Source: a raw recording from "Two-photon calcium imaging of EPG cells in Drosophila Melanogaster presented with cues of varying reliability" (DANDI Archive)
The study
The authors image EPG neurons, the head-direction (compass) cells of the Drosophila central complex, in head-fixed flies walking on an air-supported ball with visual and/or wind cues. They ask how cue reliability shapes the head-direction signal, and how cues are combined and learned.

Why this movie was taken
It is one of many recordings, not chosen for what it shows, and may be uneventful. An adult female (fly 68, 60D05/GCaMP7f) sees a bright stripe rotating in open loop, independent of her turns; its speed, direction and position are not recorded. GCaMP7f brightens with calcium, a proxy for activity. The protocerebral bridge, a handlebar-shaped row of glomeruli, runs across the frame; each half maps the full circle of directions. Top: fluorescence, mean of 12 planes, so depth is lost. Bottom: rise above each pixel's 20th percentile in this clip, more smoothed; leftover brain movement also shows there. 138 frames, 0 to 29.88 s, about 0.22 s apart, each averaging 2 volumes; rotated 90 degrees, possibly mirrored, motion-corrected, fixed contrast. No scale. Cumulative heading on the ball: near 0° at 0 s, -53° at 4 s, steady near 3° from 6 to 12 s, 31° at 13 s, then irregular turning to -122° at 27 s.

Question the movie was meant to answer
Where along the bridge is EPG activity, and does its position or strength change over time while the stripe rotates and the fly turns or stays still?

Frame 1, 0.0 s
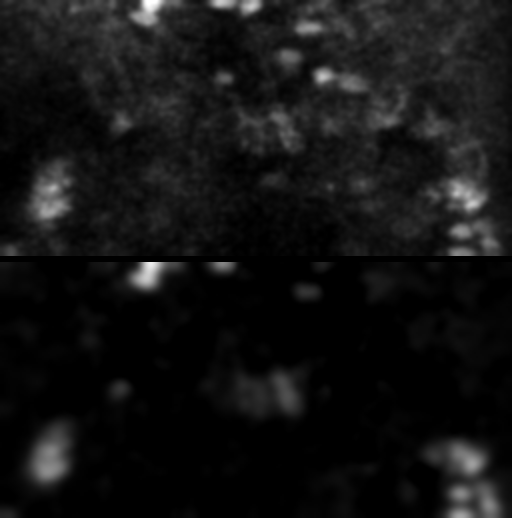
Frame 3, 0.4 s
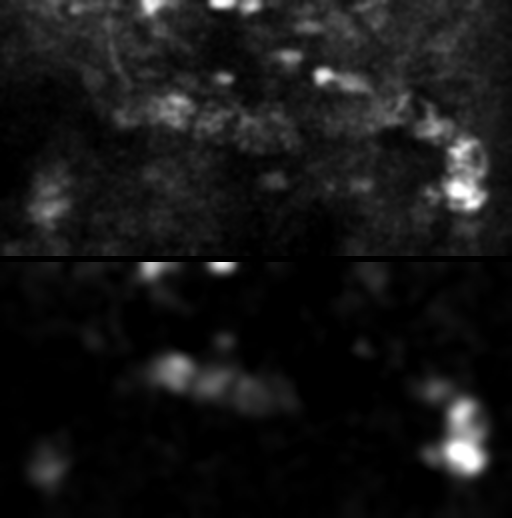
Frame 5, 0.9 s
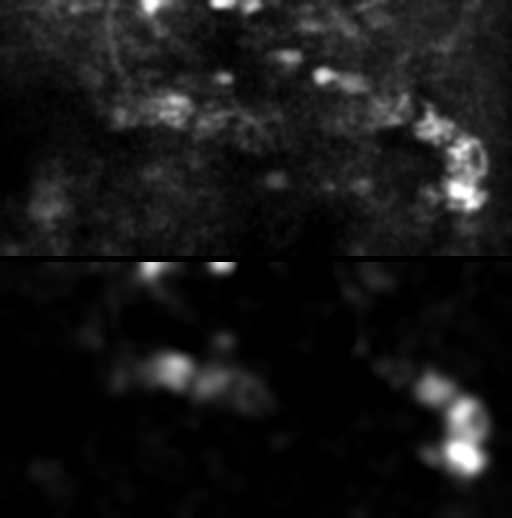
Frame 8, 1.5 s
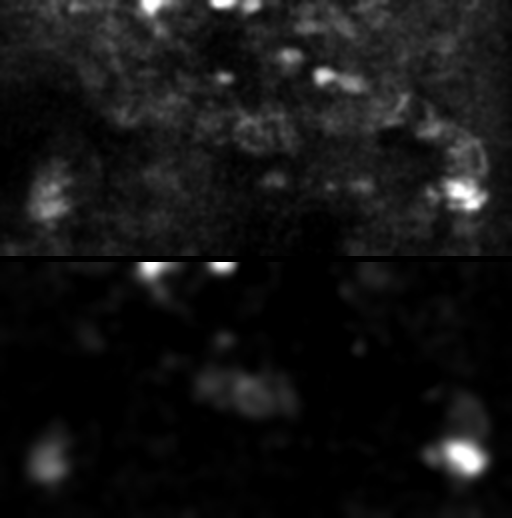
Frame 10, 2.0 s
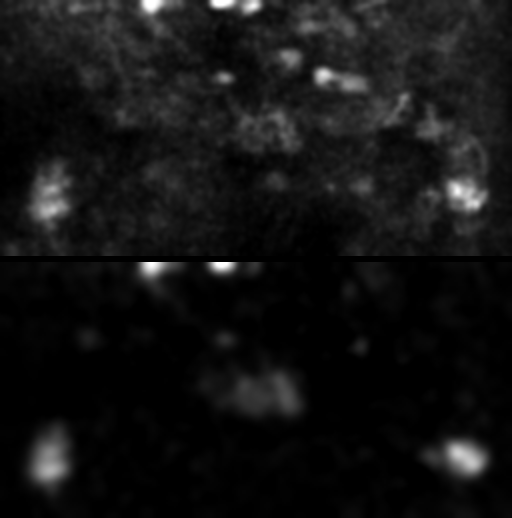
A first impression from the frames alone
The swing reverses sign but the far point keeps its clock phase. Seen: before 13.5 s the bump leaves its return point in one direction, with far points near 0.7, 4.8, 6.8, 8.5, 10.5 and 12.2 s. After 15.5 s it leaves in the opposite direction, yet far points at 16.6, 18.3, 20.3, 22.3, 24.2, 26.2 and 27.9 s fall within a few tenths of a second of the same 1.93 s grid. In signed direction this is about a half-cycle inversion. Inference: a bump tugged weakly by a rotating cue should wiggle with a phase set by its mean position, so moving the mean by roughly half the ring would invert the wiggle. The mean moved very roughly three glomeruli. The alternative is a pulse that attracts the bump toward one fixed ring location once per cycle, from either side.

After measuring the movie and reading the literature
Compass bump swings reverse yet keep their timing
In one recording, while a bright stripe circled a fly, its internal compass signal rocked to one side in six of six cycles and, after one shift to a new part of the ring, to the other side in seven of seven, yet kept returning to a similar part of the ring on nearly the same rhythm; why is not settled.

The test that would decide the mechanism, bump phase against known stripe position, cannot be run, because stripe position, speed and direction are missing. What can be said is about the bump's motion in one recording.

The fly's compass is a bump of activity on a ring of neurons, displayed twice along the bridge. Here the bump mostly does not follow the stripe; it rocks. I straightened the bridge and read ring position in every frame. Before 13.5 s the bump left its return zone in one direction in 6 of 6 cycles; after 15.5 s it left in the other in 7 of 7, in both halves separately. That is seen. The passage between happens while the bump is almost flat, so the 'circuit' is not established.

Timing is kept, approximately. All 15 returns fit one 1.95 s grid with 0.06 s scatter, though 8 of 8 later returns came slightly late against a forecast from the early ones. Far points scatter 0.15 s. With the period fixed at 1.93 s, far points shift 0.30 s between epochs and the signed swing 217° (203-237°), not 180°. With the 1.895 s period of the same fly's other movie the far-point match worsens to 108°. Sampled heading was constant at 6-12 s while rocking continued.

Why it reverses is untested. A rotating tug inverts when the mean moves half a ring; a fixed-location pulse inverts when the bump changes sides. The mean moved 159-201°, so epoch phases hardly separate them. Motion within cycles favours mainly push-pull: the direction index is -0.08 to -0.29, matched in size by 1 of 170 kept rotating simulations and 1211 of 1211 fixed-axis ones. But a pure fixed axis predicts 173-189°, so it fails on phase. The same fly's other movie weakens the index: early there, the bump turned about three times with an index of only 0.12-0.26. I withdraw a second control, whose ring reading failed. I give a mixed drive about 45% and a rotating tug on an unevenly sampled ring about 40%.

The 12-plane mean can merge glomeruli into steps and may create the fixed-axis look; it is unlikely to create the reversal in both halves.

Of two other fast-stripe movies, none shows the reversal, and neither had an equivalent shift, so this is one event in one fly. The source paper, PMC12321575, the nearest I opened, used stripes up to 200°/s and may show such responses in Extended Data Fig. 7, which I could not view; its text does not report this. Three earlier compass papers were not readable. A weak fast cue making an attractor wobble is expected, so this is a modest case needing the stripe record.

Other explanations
1) Rotating tug, phase set by mean position, possibly on an unevenly sampled ring (about 40%). For: a negative-rotating cue predicts -159° (=201°), inside or near 203-237°; simulations of it include 217°; it explains 0.45-0.48 of held-out variance; plateaus also occur in other5, other3 and slow other6, so stepped geometry may produce them; other5 shows real turns can give a low index. Against: index matched in only 1 of 80 matched simulations; adding the opposite direction improves held-out fit. Epoch phase alone cannot decide.

2) Pure fixed-location pulse (about 5%). Against: phase shift above.

3) Coincidental alignment (5-10%). Any two phases fall within ±56° about 31% of the time and the period was free. Against: 15 of 15 returns on one grid.

4) Fly's own turning (below 3%) as source of the rhythm: sampled heading constant 6-12 s. Turning around 12-16 s may have moved the mean; untested.

5) Motion or light leak (about 1%): both halves move together, background not usefully periodic.

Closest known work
Nearest paper opened: PMC12321575 (passages), same dataset. Same: an EPG bump pulled by a visual cue through plastic ring-neuron weights, and open-loop fast stripes used. Differs: text read treats offset, width, amplitude and remapping, not within-cycle phase. Left as new: one event of reversed swing with a roughly kept rhythm.
PMC5328262 (opened, passages): model with plastic landmark-to-ring mapping; no fast open-loop wobble in passages read.
PMC5440168 (opened, passages): angular-velocity integration in closed loop or darkness; no rotating open-loop stripe found.
PMC11446847, PMC11349202, PMC4699100: seen in search results only, not opened.
PMC4704792, PMC8115876, PMC7753972: requested, not in the open collection, so the key earlier fly-compass papers are unchecked.
From general knowledge, a weak fast cue makes an attractor bump wobble.

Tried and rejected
Withdrawn: other3 as a positive control for direction. Its embedding is not a proper ring (0.11 turns against about 1.8), and its two direction measures disagree in sign (-0.45 and +0.10). Only other5 remains, and its early part is weak.

Rejected as indecisive: epoch phase shift as rotating-versus-pulse test (changes about 15° per 0.01 s of period). No usable light-leak clock. Path at 13.5-15.5 s unresolved. First simulations lacked bridge geometry; repeated with it and with randomised, movie-matched settings (few rotating runs kept, 80 and 90 of 1521 each, against 1211 fixed-axis, so the comparison leans on my model choices). Reversal in other5 and other3: location clock phases drift about 10-30°, none inverted.

Projection, averaging, excerpting: the 12-plane mean can merge glomeruli and create the steps and plateaus, so it could produce the apparent fixed axis. It is unlikely to produce 6 of 6 against 7 of 7 in both halves. Frames of 0.22 s blur timing by about 0.1 s. Each position was scaled by its own 10th and 95th percentile in this clip, which could bend phase. A 30 s excerpt holds one transition.

